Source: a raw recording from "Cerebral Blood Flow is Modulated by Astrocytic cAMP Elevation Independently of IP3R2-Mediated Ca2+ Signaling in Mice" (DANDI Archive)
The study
Astrocytes wrap the brain's blood vessels. The authors ask whether a rise in astrocyte cAMP changes vessel diameter, and whether that needs calcium release through the IP3 receptor type 2 (IP3R2). bPAC, a bacterial enzyme that makes cAMP under blue light, is expressed in mouse cortical astrocytes by AAV.

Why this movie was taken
It is one of many recordings from knockout and wild-type mice; nobody chose it for what it shows, so it may be uneventful. An awake female IP3R2 knockout mouse, 14 weeks, receives 1 s of blue light at 14.2-15.2 s; an even flash then is light leaking into the camera. Somatosensory cortex is seen from above with a one-photon macroscope. Left: fluorescence of a red astrocyte calcium indicator (brighter when calcium rises); vessels are dark and single cells are not resolved. Right: smoothed change from the first 14 s, -20% black, mid-grey none, +20% white. Blood volume, movement and bleaching also change brightness; none is corrected. Excerpt 0-89.4 s, 150 frames, three raw frames averaged in each (0.6 s per frame). Spatial scale not recorded; the view may be rotated or mirrored.

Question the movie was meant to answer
Without IP3R2, does astrocyte calcium signal or vessel appearance change after the light pulse, and if so when, where and in which direction?

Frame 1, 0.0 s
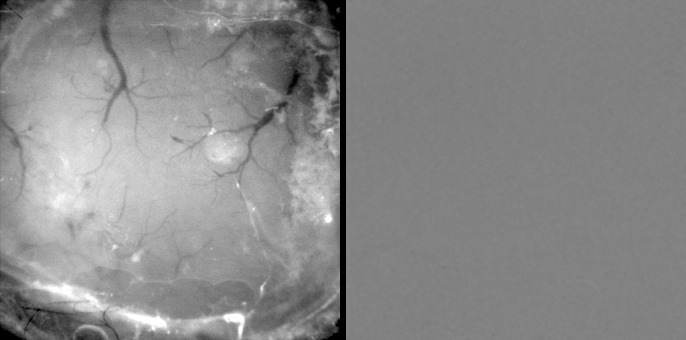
The astrocytes of this awake mouse's somatosensory cortex are close to their own resting level, with the light pulse still 14 s away. The change map is almost uniformly mid-grey, so no region departs clearly from the baseline average, though that average includes this moment.

Astrocytes tile the cortex and press endfeet against its vessels, whose diameter is set by contractile smooth muscle and pericytes. The glow is pooled indicator fluorescence from many astrocytes, plus some background. Branching surface vessels stand out dark because blood carries no indicator and haemoglobin absorbs light; arteries and veins cannot be told apart safely here.

In astrocytes generally, Gq-coupled receptors, including those for noradrenaline released during arousal, generate IP3, which opens IP3R2 on the endoplasmic reticulum and releases calcium. This knockout lacks that main release route, although entry across the plasma membrane and other stores remain. Blue light will make bPAC convert ATP to cAMP, probably engaging PKA and Epac, and so test whether cAMP can alter calcium or vessel tone without IP3R2.

A later darkening could mean less calcium, but also vessels dilating and more blood absorbing the light. Because the mouse is awake, spontaneous arousal or movement could also shift the signal.

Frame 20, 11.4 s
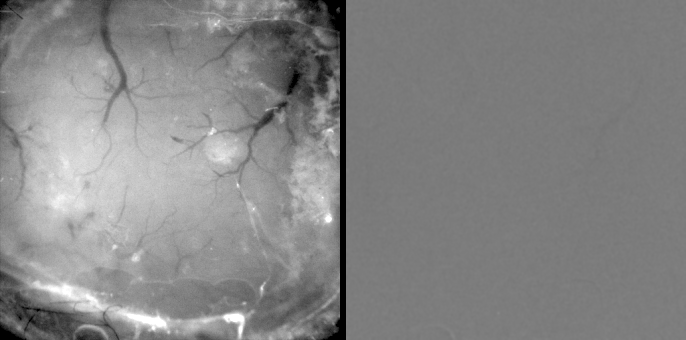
The astrocyte network stays at rest through these 11 s of baseline: indicator fluorescence shows no local rise or spreading calcium wave. The whole cortex instead rises and falls evenly by under one percent, in a slow rhythm of roughly 3 to 5 s. Either this mouse had no strong arousal, or any arousal evoked too little astrocyte calcium to show in this pooled signal. The latter is plausible without IP3R2, but quiet rest alone cannot show that the knockout is the reason.

The surface vessels keep their branching and apparent width, but take part in the same rhythm. Faint pale traces run along both large trees and the vessel near the opposite edge at 4.8-5.4 and 8.4 s, with faint dark ones at 7.2 and 10.2-11.4 s. The vessels change about half a second before the tissue brightens or dims, which fits slightly varying blood content better than calcium. Vasomotion could cause it; heartbeat or breathing, sampled slowly, could look similar. Since bPAC has not yet been driven, these pale and dark traces belong to the background against which any light response must be judged.

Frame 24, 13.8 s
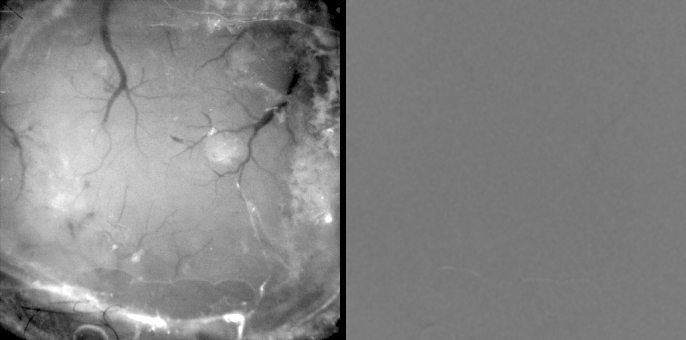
The astrocytes and vessels are still at rest just before the light pulse, and the frame at 13.8 s shows no even flash to suggest that bPAC is already being driven. Indicator fluorescence rises and falls almost evenly across the cortex, ending about one percent lower at 13.8 s. That is little more than the earlier swings, so it is no sign of falling astrocyte calcium.

The vessels continue their small baseline rhythm: the dark trace of 11.4 s gives way to a faint pale one at 12.6 s, and a faint dark trace returns on the large tree beside the round patch at 13.8 s, without visible widening. Swings this size have recurred without movement, so slightly varying blood content is the likelier cause. The brain probably also moves a little under the window, because thin bright lines appear at 13.8 s along the scalloped tissue border, where a tiny shift of a sharp boundary would produce them; calcium rising in astrocytes should instead give a broader patch. Thin lines at edges after the pulse will therefore be weak evidence of a cAMP effect.

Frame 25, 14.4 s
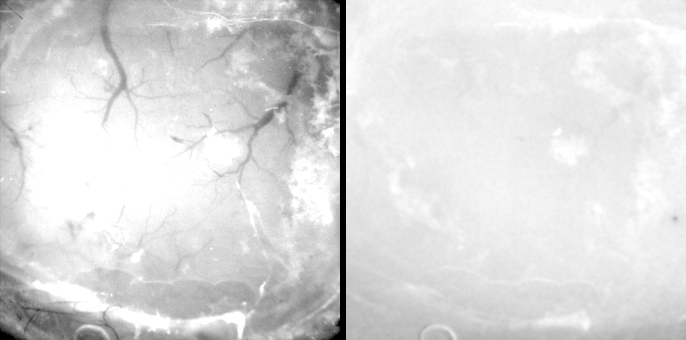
BPAC in the astrocytes is now under blue light, so cAMP synthesis has probably begun, but this frame cannot show any response. The whole view brightens within one 0.6 s step, with no starting point or spread. Even the ring-shaped object beyond the tissue border gains light, so this is the expected leak of blue light into the camera rather than astrocyte calcium.

The gain is not perfectly even: the round patch and pale tissue near the window's edge brighten most. These were already bright, so they probably scatter more blue light or fluoresce under it; a local calcium rise cannot be read here.

The vessels keep their course and apparent width, their paler look fitting added light rather than lost blood. In other work, light-activated bPAC stays active for many seconds in the dark, so cAMP could keep building after the pulse. Some red indicators also brighten briefly after blue light, so early residual brightness will need caution.

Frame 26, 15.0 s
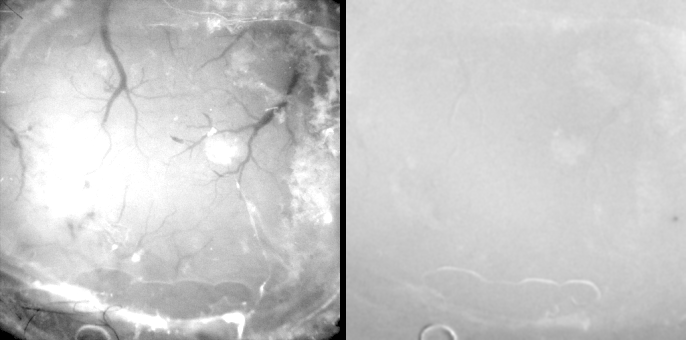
The light is still driving bPAC or has only just stopped, so cAMP is probably building in the astrocytes, but no calcium or vessel response can be separated out yet. Brightness falls back across the whole cortex together, and the extra gain of the round patch shrinks with it, as expected if this frame averages moments with and without blue light. The remaining excess is mostly leak, perhaps with some blue-light brightening of the indicator itself.

The brain has probably shifted under the window. The scalloped tissue border now carries a sharp bright line, and the ring-shaped object beyond the tissue shows paired bright and dark rims, which astrocytes could not produce. Faint lines along the forked surface vessel fit the same shift, since it keeps its width; its finer branches reappear only because the glare has eased. The mouse may have moved in reaction to the light, so arousal could confound any later change.

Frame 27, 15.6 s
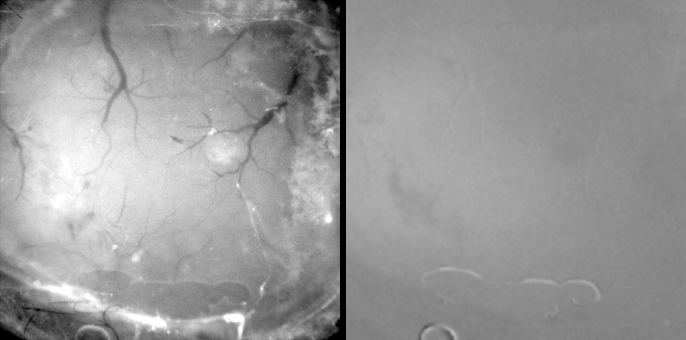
The blue light is off and the leak has gone, but bPAC probably keeps making cAMP in the astrocytes. Most of the cortex has fallen back towards baseline within one step. An excess of a few percent remains, about 6% over the cortex around the upper forked vessel and under 3% around the other large vessel tree. Because it is broad and immediate, it fits blue-light brightening of the indicator at least as well as a calcium rise; a decay without spread would favour the former.

The round patch, which gained most under the light, now gains only about three quarters as much as its surroundings, as does an irregular area in the brightest cortex. Camera saturation is unlikely, since the patch could brighten far more during the light. They probably hold more constant, unresponsive fluorescence or less responsive indicator, so falling astrocyte calcium cannot be inferred.

The brain probably remains slightly displaced, since the tissue border keeps its bright line. Both large vessels carry faint pale lines without visibly changing width, so constriction cannot be claimed.

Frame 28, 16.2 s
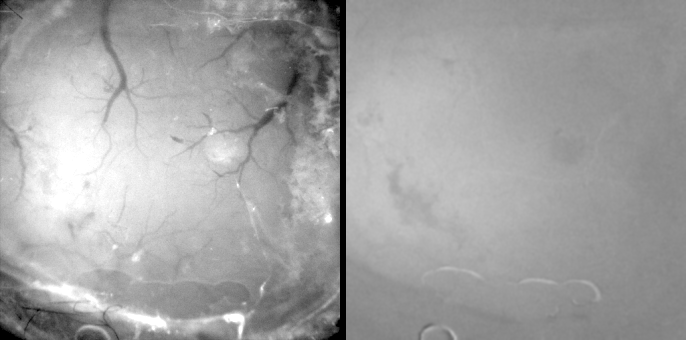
The astrocytes of this knockout cortex are probably raising their calcium. Indicator fluorescence climbs again about a second after the light ended, to about 9% over the brightest cortex around and below the upper forked vessel and 4% around the other large vessel tree. Leak cannot explain a rise in the dark. Blue light does brighten some red indicators, but in R-GECO1 that effect decays with time constants of about a second or less (PMC3586699), and no such decay has appeared, which weakens my earlier preference for that reading. The rise appears broadly within one step, with no travelling front.

If it is calcium, it needs a source other than IP3R2, perhaps entry across the plasma membrane or other stores. cAMP could drive it, but so could arousal, and one recording without a no-bPAC control cannot separate them.

The round patch and irregular area again gain about three quarters as much as their surroundings. An unchanged fraction is what constant, unresponsive fluorescence mixed with the indicator would give. The vessels keep their width and the pale lines on the upper fork fade, so constriction is not a visible cause; some displacement persists at the tissue border.

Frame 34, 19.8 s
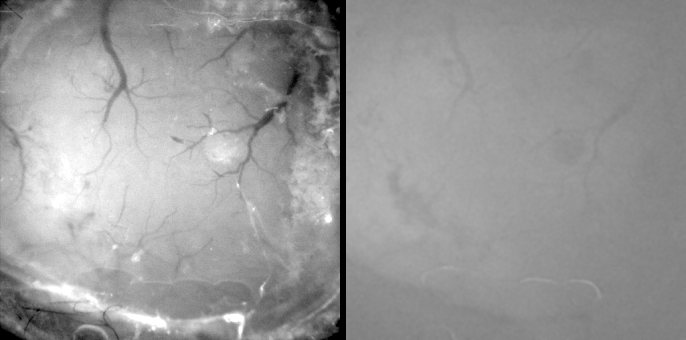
The astrocytes' probable calcium rise peaks and then recedes, and the surface vessels now probably begin to fill with more blood. Indicator fluorescence reaches a broad maximum near 17 s, about 2 s after the light ended and 11% above baseline over the brightest cortex, then falls, fastest after 18.6 s, to about half that gain at 19.8 s. The round patch and irregular area stand out less as their surroundings fall, always gaining the same smaller share.

From 19.2 s a dark trace strengthens along the upper forked vessel, and by 19.8 s both large trees carry one, at least twice as strong as any before the light. It deepens while the surrounding cortex is dimming, so it is not just vessels lagging behind brighter tissue. The tissue-border lines are fading meanwhile, so movement explains these traces less well than extra blood, although no widening is measurable. Extra haemoglobin could also dim the cortex, so the decline need not be calcium alone.

Vessels changing after the calcium signal would fit cAMP acting without IP3R2, but arousal could produce the same sequence.

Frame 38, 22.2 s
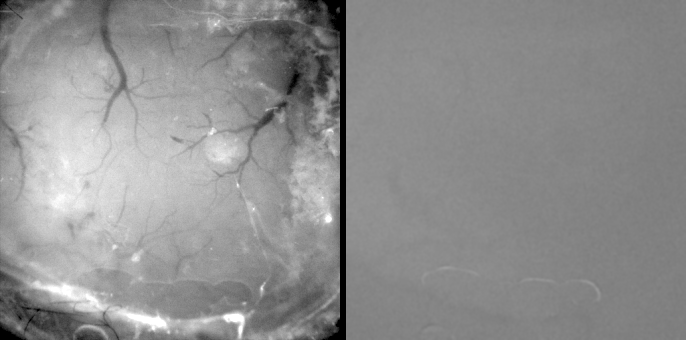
The astrocytes' probable calcium rise is ending, about 7 s after the light. Indicator fluorescence falls across the cortex and is close to baseline by 22.2 s, leaving about 2% over the brightest cortex, where it lingers longest. The round patch and irregular area fade from the change map in proportion to their surroundings, as expected if they took a smaller share in the same rise. cAMP was not measured but may still be high, so calcium would not simply track it; pumps or closing entry routes could end the rise. A brief arousal or slow recovery of the indicator from blue light would also fit.

The vessels show no sustained dilation: their dark traces weaken after 20.4 s and are almost gone by 21.6 s, without any visible change in width. The brain scarcely shifts while they fade, and they were strongest when the tissue had already dimmed. A blood-volume increase lasting only a second or two therefore explains them best. It may be a response to the light or an unusually deep swing of the rhythm already seen at rest, and one episode cannot separate these.

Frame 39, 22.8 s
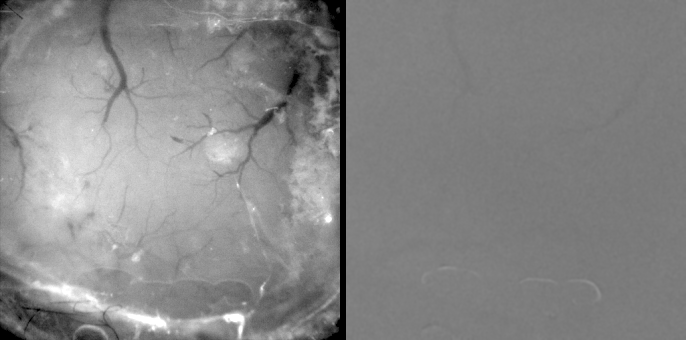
The astrocytes' indicator signal has now returned to about its pre-light level, 7 to 8 s after the pulse, and the last slight excess over the brightest cortex is gone. The final drop is small, nearly even across the cortex and complete within one step. Flicker or a little more light-absorbing blood could therefore contribute, and it need not mark a sudden fall in calcium.

The upper forked vessel and the upstream limb of the other large tree again carry very faint dark traces. Because the surrounding cortex is now at baseline, the traces cannot simply be vessels lagging behind brighter tissue. The tissue-border lines barely change, which gives no sign of a fresh shift. A slight increase in blood volume is therefore plausible, but neither vessel visibly widens, and such traces have come and gone, even before the light. Only traces that persist or strengthen would support dilation driven by astrocyte cAMP without IP3R2.

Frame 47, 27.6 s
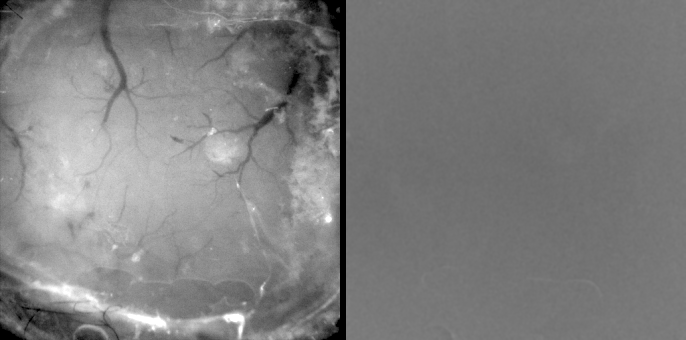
The astrocytes' indicator signal slips below its pre-light level over these 5 s, with no second calcium rise. The dip is broad, perhaps slightly deeper over central cortex, and by 27.6 s amounts to about two percent. Calcium may be undershooting after the earlier rise, but more haemoglobin in the small vessels of the cortex, or bleaching, could dim it too.

The surface vessels do not sustain the dark traces of 22.8 s, which are gone by 23.4 s, so this interval gives no support to a lasting dilation. Instead, faint pale traces appear along both large trees and a vessel near the opposite edge, clearest around 25.2 s and weaker by 27.6 s. They are little stronger than those at 4.8-8.4 s, before the light, so they probably continue the resting rhythm of blood content. Vessels dimming less than nearby indicator-filled tissue would add to them. The tissue-border lines fade late, suggesting the brain is settling back. No vessel visibly narrows, so a delayed cAMP effect on tone remains unproven.

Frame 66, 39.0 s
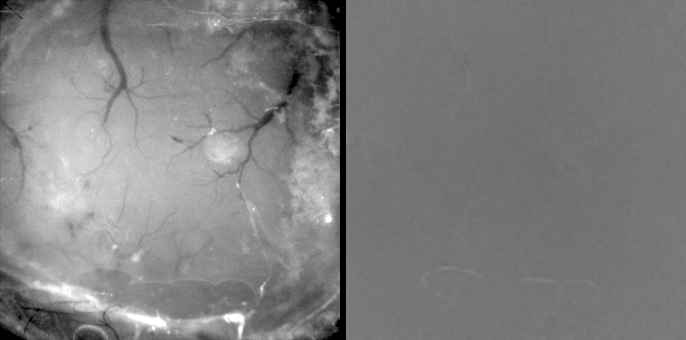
The astrocytes of this knockout cortex show no second calcium rise up to 39 s, about 24 s after the light. Their indicator signal swings across the whole field between about 1 and 3% below its pre-light level. This fits bleaching plus varying haemoglobin as well as lower calcium.

The large surface vessels carry faint pale traces at 29.4, 32.4-33.0 and 35.4-36.0 s, fading each time. Both trees take part together, and the tissue brightens about half a second after them, so blood content probably falls briefly and recovers. The spacing of 3 to 4 s matches the swings before the light. It is faster than the usual 0.1 Hz arteriolar rhythm and close to the upper end of the 0.05-0.25 Hz range studied as vasomotion in awake mice (PMC12361817); sampled heartbeat or breathing remains possible. No vessel visibly narrows, and nothing here requires a sustained change in tone.

The tissue-border lines strengthen by 39.0 s as the vessel traces fade, so movement alone explains the pale traces less well. The upper forked vessel then shows a thin dark edge beside a pale one, as a small shift would produce; my suggestion that the brain was settling back was premature.

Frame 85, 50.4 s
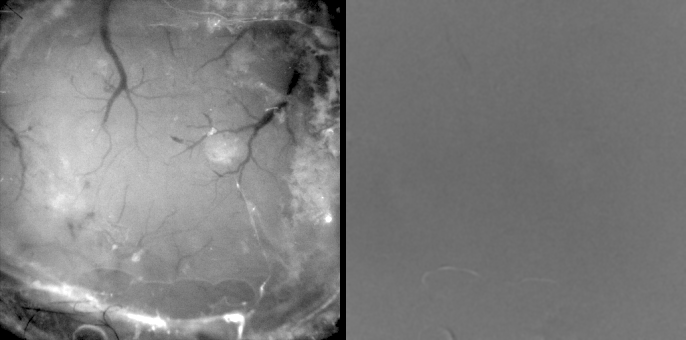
The vessels' blood content, rather than astrocyte calcium, is what probably varies here, 24 to 35 s after the light. A faint dark trace on the upper forked vessel at 40.8 s reverses, and at 42.6-43.8 s pale traces run along both large trees and the vessel near the opposite edge, then are almost gone by 44.4 s. They return more weakly at 46.8-48.0 s, mainly on the tree beside the round patch, and fade again. The tissue-border lines do not strengthen with them, so a brief loss of blood explains them better than a shift, although no vessel measurably narrows. This repeated coming and going resembles the rhythm before the light and fits vasomotion or fluctuating arousal, not a lasting cAMP-driven constriction.

The astrocytes' indicator signal stays about 1 to 3% below its pre-light level. It brightens by about two percent just after the vessels turn pale, across the whole field, as expected when less haemoglobin covers the tissue; no separate calcium rise is needed. At 50.4 s a faint dark edge by the upper forked vessel and a rim on the ring-shaped object suggest small residual movement rather than dilation.

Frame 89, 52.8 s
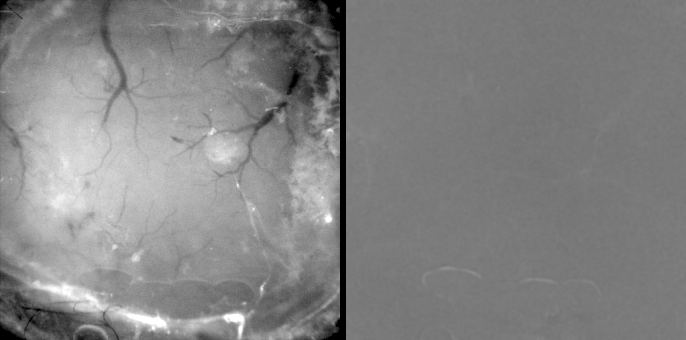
The cortex probably loses a little blood here, first visibly from the surface vessels. Pale traces appear along both large trees by 51.0 s, are clearest at 51.6 s, when the vessel near the opposite edge also carries one, and mostly fade by 52.8 s. They follow trunk and branches whatever their direction, which fits less haemoglobin better than a shift. The brain does move, however: the tissue-border lines weaken at 51.6 s, then strengthen, while the ring's rim does the reverse, so movement may contribute. No vessel measurably narrows.

The astrocytes' indicator signal meanwhile climbs by about two percent, over most of the cortex, to about one percent below its pre-light level. Less blood in small vessels could unmask fluorescence, and this partly hides the vessel traces; a slight calcium rise remains possible. The recovery means bleaching alone cannot explain the earlier dip. Some 37 s after the light, another turn of the spontaneous rhythm remains likelier than a delayed cAMP effect.

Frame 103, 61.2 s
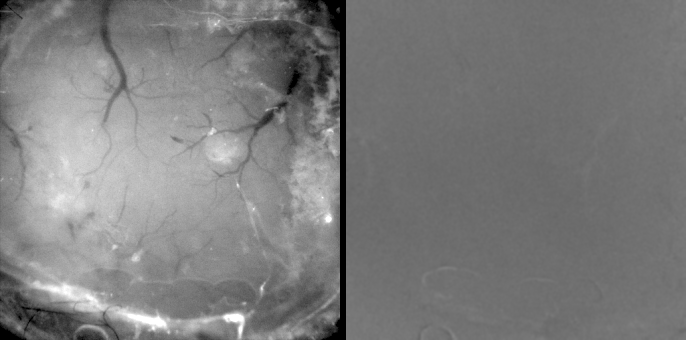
The astrocytes of this knockout cortex remain without a second calcium rise, 37 to 46 s after the light. Their indicator signal wavers almost evenly across the field and ends about two percent lower at 61.2 s, back within the earlier dip. The near-recovery at 52.8 s was therefore a passing fluctuation. Slightly more haemoglobin in small vessels, lower calcium or bleaching could each contribute to the renewed dimming.

The surface vessels probably lose a little blood together at 57.0-58.2 s. The pale trace is clearest on the tree beside the round patch; the upper forked vessel and the vessel near the opposite edge brighten at the same moment, about half as strongly, and all have faded by about 59 s. Shared timing with unequal strength suggests one common influence, such as a blood-volume or vasomotor rhythm, acting unequally on different vessels. The ring's rim is strongest earlier, at 55.8 s, so movement does not simply account for the traces, though the weakening tissue-border lines at 61.2 s show that the brain still shifts. No vessel measurably narrows, and no lasting cAMP effect on tone appears.

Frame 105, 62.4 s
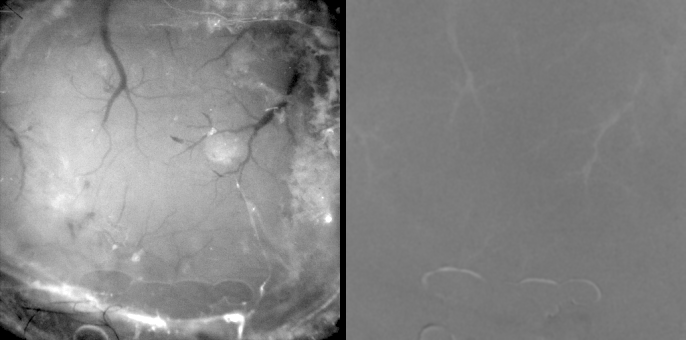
The surface vessels probably lose a little blood together, 46 to 47 s after the light. Pale traces emerge by 61.8 s along both large trees and the vessel near the opposite edge, and are clearer on the large trees at 62.4 s. They follow the trunks and both arms of the upper fork without a matching dark edge, which fits less haemoglobin better than a shift. The tissue-border lines strengthen in step, however, so brain movement may contribute, and no vessel measurably narrows.

The astrocytes' indicator signal rises by about two percent, almost evenly, to about one percent below its pre-light level. Less blood in small vessels could unmask this fluorescence; without a local source or spread, a calcium rise is not needed to explain it.

This repeats the pairing near 51.6 s. Shared timing across vessels suggests a common influence, such as the blood rhythm already present before the light, and the accompanying movement suggests that arousal may have strengthened this swing. A delayed cAMP effect is less likely.

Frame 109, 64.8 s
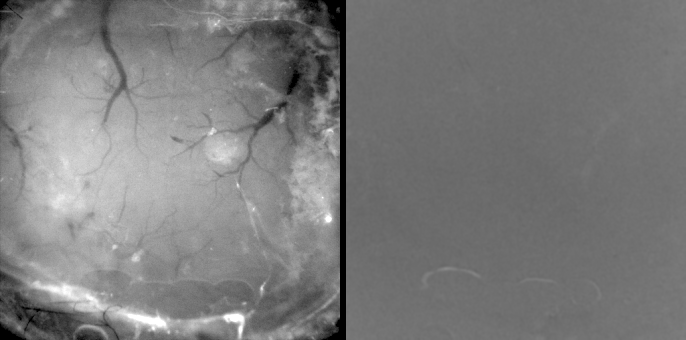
The cortical vessels probably refill with blood here, 48 to 50 s after the light, ending the brief loss seen at 62.4 s. Pale traces are still present along both large trees at 63.0 s, then fade quickly. The upper fork and the vessel near the opposite edge are almost clear by 64.2 s, while the tree beside the round patch keeps a faint trace to 64.8 s. No vessel visibly widens, and no dark trace follows, so tone returns rather than overshooting into dilation.

The astrocytes' indicator signal falls with this by about a percent or two, almost evenly, and settles slightly below its pre-light level. Returning haemoglobin could dim both tissue and vessels; a calcium fall alone would not readily erase the vessels' contrast with their surroundings. The tissue-border lines and the ring's rim weaken too, so the brain is shifting back and movement may contribute. This reversal fits a passing arousal or vasomotor fluctuation better than a lasting cAMP effect.

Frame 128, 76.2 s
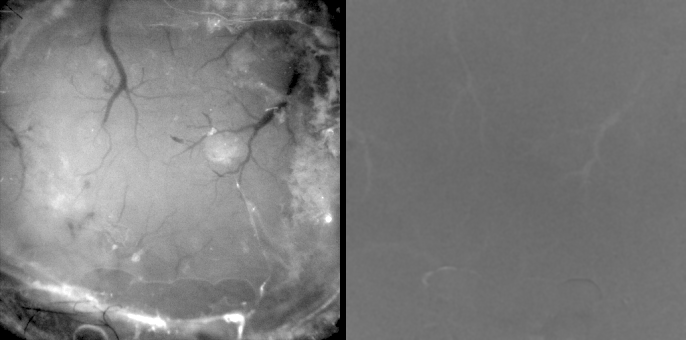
The surface vessels probably lose and regain a little blood repeatedly, up to about a minute after the light. Pale traces are clear along both large trees and the vessel near the opposite edge at 66.0 s and almost gone by 68.4 s. Weaker ones return around 70 and 72 s. Another set builds from 74.4 s, and by 76.2 s it marks both trunks, both arms of the upper fork and the vessel near the opposite edge; on the tree beside the round patch it equals the 66.0 s episode, and on the upper fork it is weaker. The vessels run in different directions and show no matching dark edges, which favours less haemoglobin over a shift. The brain is still moving, though: one tissue-border line weakens while another turns dark. No vessel measurably narrows.

The astrocytes' indicator signal lies about 2 to 4% below its pre-light level, lowest near 73 s, with no second calcium rise. It brightens by about a percent with the 66.0 s traces and again, more gradually, from 73.2 to 76.2 s, so the pairing of pale vessels with brighter tissue continues. Recurrent vasomotion or arousal remains likelier than a delayed cAMP effect.

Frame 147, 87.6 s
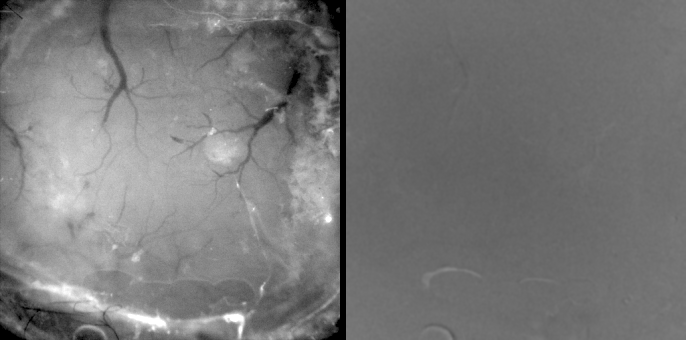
The surface vessels probably lose and regain blood together in the strongest such episode so far, about 69 s after the light. The pale traces of 76.2 s are almost gone by 78.0 s. New ones build from 82.2 s, and by 83.4-84.0 s mark both large trees into their finer branches and the vessel near the opposite edge, then largely vanish by 85.8 s. No vessel measurably narrows.

The brain also shifts: it moves sideways from 81.6 s, just before the vessels pale, by more than it did around the light pulse, and a tissue-border line switches from dark to bright by 84.0 s. The displacement outlasts the vessel traces, so it alone explains those traces poorly. This favours movement or arousal with a brief change in blood volume over a late cAMP effect.

The astrocytes' indicator signal brightens nearly evenly to about one percent below its pre-light level at 84.0-84.6 s, then drops to nearly four percent below it by 87.6 s. Haemoglobin leaving and returning could cause both, so a second calcium rise is not needed. The thin dark edge finally left along the upper forked vessel suggests residual displacement rather than dilation.

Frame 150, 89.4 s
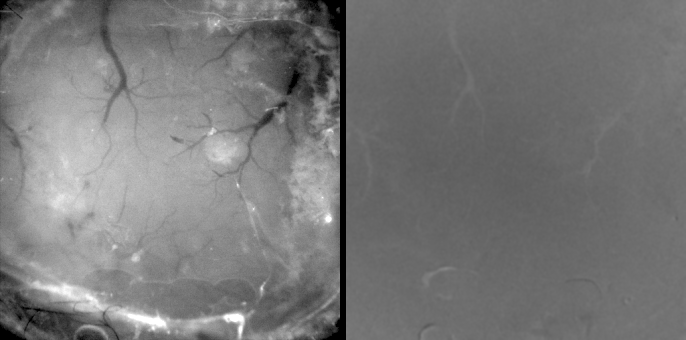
The surface vessels probably begin losing a little blood again as the recording ends, about 74 s after the light. At 88.2 s only a faint dark streak remains on the upper forked trunk. By 88.8 s pale traces replace it, and by 89.4 s they mark the trunk, both arms of the fork, the tree beside the round patch and the vessel near the opposite edge. The brain shifts too, as the ring's rim turns from bright to dark, so movement may contribute. No vessel measurably narrows.

The astrocytes' indicator signal stays about 4% low and hardly brightens with the vessels, so far lagging behind them, and no second calcium rise appears.

Overall, this knockout shows one broad signal rise, peaking about 2 s after the light and gone by 7 to 8 s. It may be IP3R2-independent calcium, but arousal or indicator effects remain possible. A brief dark trace on the vessels, near 20 s, followed it. The later pale traces repeat a rhythm of about 3 to 6 s that was already present before the light; the strongest accompanied movement, so they do not establish a cAMP effect.

